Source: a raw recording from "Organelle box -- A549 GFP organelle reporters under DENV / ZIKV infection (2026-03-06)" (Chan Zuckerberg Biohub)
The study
Live A549 human lung adenocarcinoma cells, each well carrying one GFP-tagged organelle marker, were imaged in 3D every 6 h on a spinning-disk confocal in two uninfected wells, one Dengue-infected well and one Zika-infected well. The collection allows organelles to be compared across these conditions. Nobody chose this field for what it shows, and it may be uneventful.

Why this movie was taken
It is one uninfected control field (well A2). Left: GFP-tagged TOMM70, marking the mitochondrial outer membrane, as a maximum projection that may not span the cells' whole depth; gamma 0.7, fixed contrast, and the brightest parts can saturate. Right: label-free phase reconstructed from brightfield, one plane. Scale 0.353 µm per pixel. Four frames, at 0, 6, 12 and 18 h after the first frame; filming began a few hours after virus was added to the infected wells. One frame, listed as number 3, had no cells in focus and is black; whether counting starts at 0 or 1 is not stated. Cells can move, divide or detach unseen between frames. There is no correction for bleaching, drift or focus.

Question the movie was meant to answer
Without virus, what do the mitochondrial signal and the cells' shape, number and arrangement look like over time, and does anything change?

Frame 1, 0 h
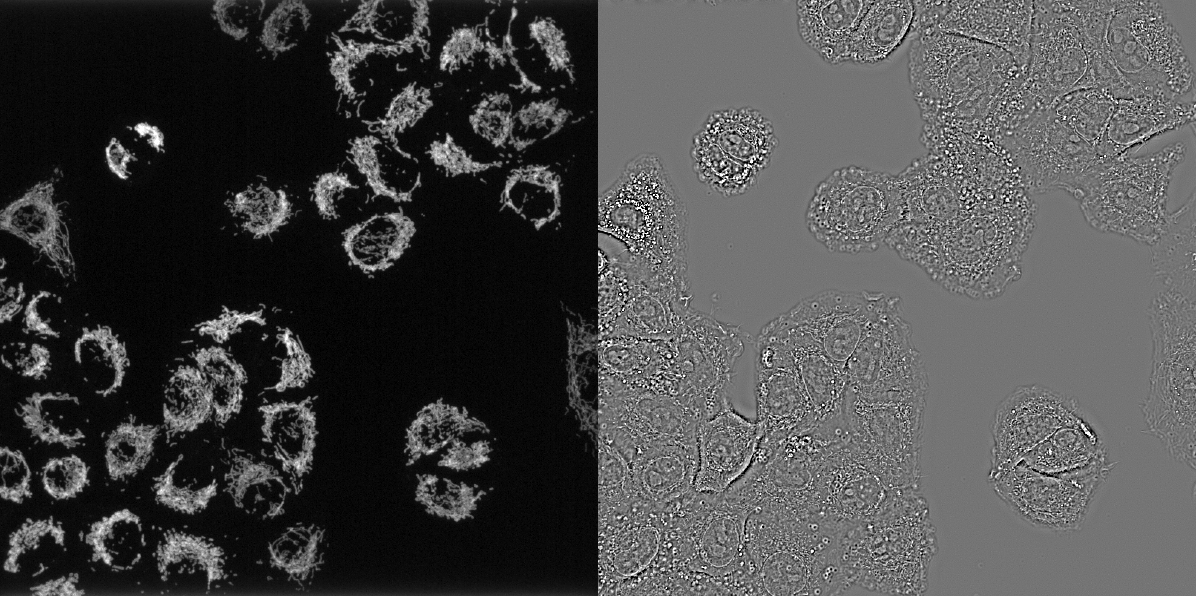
These are A549 cells, a lung adenocarcinoma line that grows as adherent epithelial islands. Their mitochondria form networks that fuse, divide and travel along microtubules while supplying ATP and taking part in metabolism. TOMM70 sits in the outer membrane, where it receives chaperone-bound precursor proteins for import; in other work it also links mitochondrial MAVS to antiviral signalling through Hsp90 [PMC12667937]. Dengue virus has been reported to impair mitochondrial fusion in A549 cells [PMC4696832], so these uninfected cells show how much the network changes through growth, division and migration alone.

At the start the culture looks healthy and subconfluent: flat cells share borders in islands and cover a little over half the substrate, leaving room for spreading. Most mitochondria are threads crowded around nuclei, often as a crescent on one side, probably reflecting microtubule organisation, while the thin cell margins hold few. Such elongated mitochondria are typical of A549, where low DRP1 was found to limit fission [PMC3447926]. The isolated three-cell cluster may descend from recent divisions, and the large cell beside it, at the field's edge, has long, sparse filaments. One compact, granular island about 30 µm across differs: it holds two nuclei pressed together, with an intense mitochondrial cap on the outer side of each. It is therefore a close pair of cells or one binucleate cell, perhaps left by a recent division; tight packing or a higher GFP level could explain its brightness.

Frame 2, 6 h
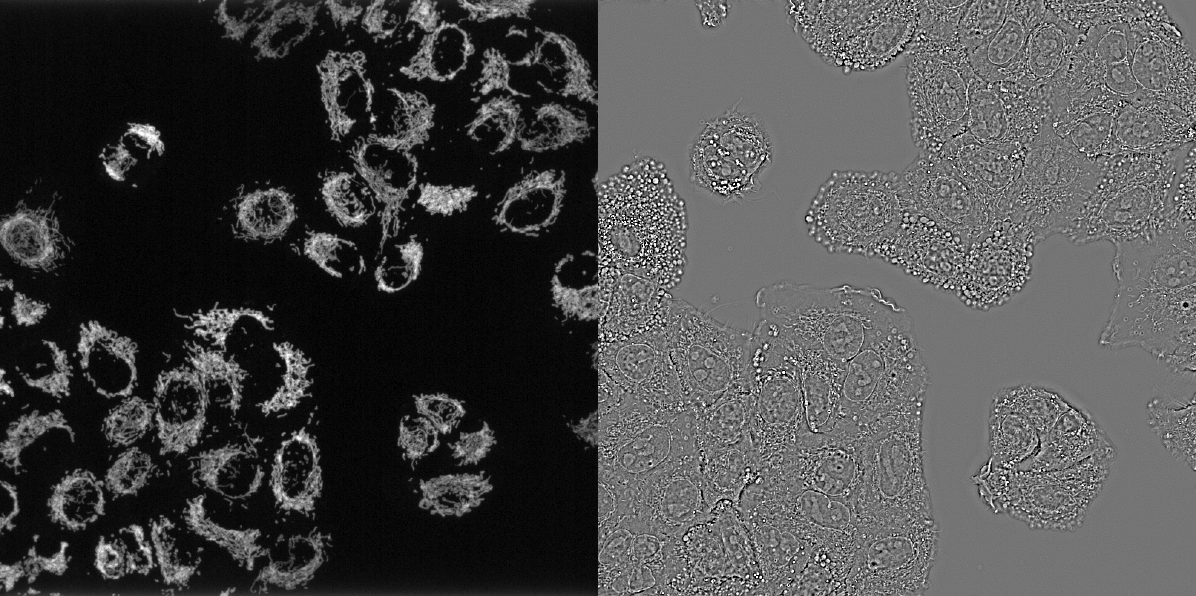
The uninfected cells keep their tubular mitochondrial networks as the islands grow and rearrange; cell cover rises from about 57% to 62% of the field. The isolated cluster now holds four nuclei and four mitochondrial masses instead of three. Two small ones lie where the largest was, so that cell probably divided unseen and shared its mitochondria between daughters. At the lower tip of the neighbouring island, two cells with compact crescents lie where one large oval network was, perhaps another division, though migration could also explain it.

Within the large lower island, crescents have turned, spread or closed into rings, probably following nuclear movement and microtubule rearrangement, and the open cleft along its upper side has largely closed as cells spread together. The cell with trailing filaments at the left margin has become rounder, gathering its mitochondria around the nucleus. A ruffled, thin lamella on the lower island's upper edge suggests active protrusion. The thin cell with long filaments beside the cluster is no longer there; a broad flat lamella now enters nearby, either that cell moved or a newcomer. Several cells at island borders look more granular in phase; vesicles, lipid droplets or focus could contribute.

The compact binucleate island remains poorly spread, with its two bright caps. Its nuclei have visible outlines and nucleoli, so it is in interphase rather than mitosis, and fine processes around its rim show that it is attached. Slow spreading is likelier than division; stress remains possible.

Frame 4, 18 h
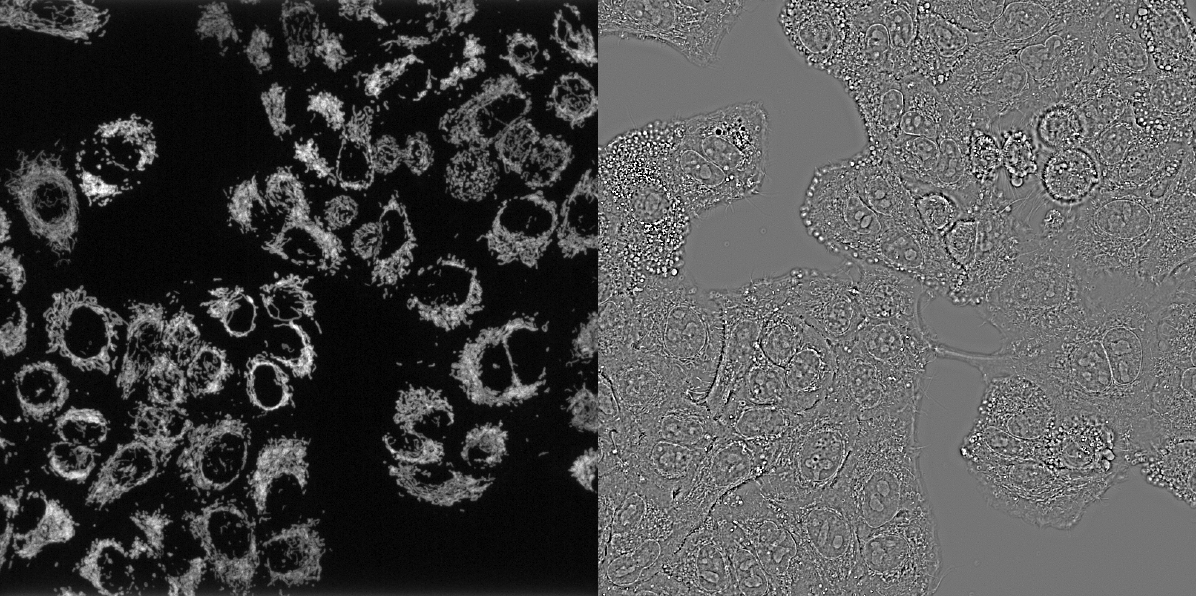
The uninfected cells are dividing and closing the gaps between islands; cells now cover about 78% of the field. In the upper island, two small rounded daughters are still joined at a narrow waist where their mitochondria meet, indicating cytokinesis. Beside them, a round cell about 19 µm across has short mitochondria scattered throughout, with roughly a third more free ends per length than the field as a whole, as expected in mitosis; in other cells, CDK1-driven DRP1 activity fragments the network so both daughters inherit a share [PMC7998912]. Another rounded cell touches it, its mitochondria overlapping a neighbour's. Two more small round cells nearby are probably recent daughters. Below, two nuclei lie within one mitochondrial mass, a thin mitochondrial strand running along their contact; no cell border is visible beyond that contact, so this is probably one binucleate cell, though close neighbours are possible.

The upper and lower islands now touch, the isolated cluster has met cells beside it, and a thin process spans a remaining gap. Outside the rounded cells the networks have not generally broken up: tubule width and length are close to those at 6 h.

The compact two-nucleus island has probably spread and joined the left island. Two nuclei again lie pressed together there, still with unusually bright mitochondria, now spread over nearly twice the area. That favours slow spreading over lasting stress, though the missing 12 h view means its path was not followed. So mitochondrial fragmentation and cell rounding occur here without virus.

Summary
These uninfected A549 cells ran a normal epithelial programme: they spread, divided and merged their islands, while the mitochondrial networks followed changes in shape and cell cycle. TOMM70 marks the outer membrane, so it reports where mitochondria lie and how connected they look, not how well they respire or import protein.

At 0 h, flat cells formed separate islands, most with tubules crowded around the nucleus in crescents or rings. By 6 h, crescents had turned or closed, a cleft in the lower island had largely filled, a ruffled lamella protruded from it, and the isolated cluster had gone from three nuclei and mitochondrial masses to four, probably by division. By 18 h, the islands had met and more cells filled the field. A rounded pair still joined at its waist, and a round cell with scattered short mitochondria beside it, indicate cytokinesis and probable mitosis. A compact island with two nuclei and two bright mitochondrial caps, poorly spread at 0 and 6 h, had probably spread and joined the left island, so lasting damage is unlikely. The 12 h view is missing, so the steps between were unseen.

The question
The movie answers this partly. Without virus, mitochondria in most interphase cells stay tubular and perinuclear at 0, 6 and 18 h, with no general collapse or loss of signal: mean brightness within mitochondria falls by only about 5%, and tubule width and length hardly change. Cells cover about 57%, 62% and 78% of the field, and by eye visible nuclei rise from roughly 40 to 50 to 65, through division and perhaps also entry from outside. Rounded mitotic-looking cells are absent at 0 and 6 h; at 18 h several cluster together and at least one pair is dividing. Two other uninfected fields already hold similar round cells at 0 h, so their timing here is probably chance. Rounding or fragmentation alone therefore cannot mark infection. One field, 6 h or longer gaps and no infected comparison here leave rates and viral specificity unresolved.

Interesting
1. At 0 and 6 h, two cells at the upper and side borders of the lower island hold mitochondrial crescents between nucleus and free edge. This could supply ATP to protrusions, or follow polarised microtubules. I am fairly sure of the position and unsure of the cause. Test: scratch the layer, image every few minutes with a microtubule dye, and disrupt kinesin or Miro1.

2. At 18 h, two nuclei share one mitochondrial mass, with a thin strand running exactly along their contact and no visible cell border beyond it. Failed cytokinesis would make a binucleate cell; two touching cells would look similar. I am moderately confident it is binucleate. Test: label membrane and DNA, and film frequently through division.

3. Cells at island edges, especially in the left island, fill with refractile granules by 6 h, and some still have them at 18 h; in one left-island cell they were crowded around the nucleus at 0 h. Lipid droplets, lamellar bodies or endosomes are possible. I am fairly sure they are real, unsure what they are, and focus may exaggerate them. Test: BODIPY and LysoTracker staining, scored by distance from the edge.

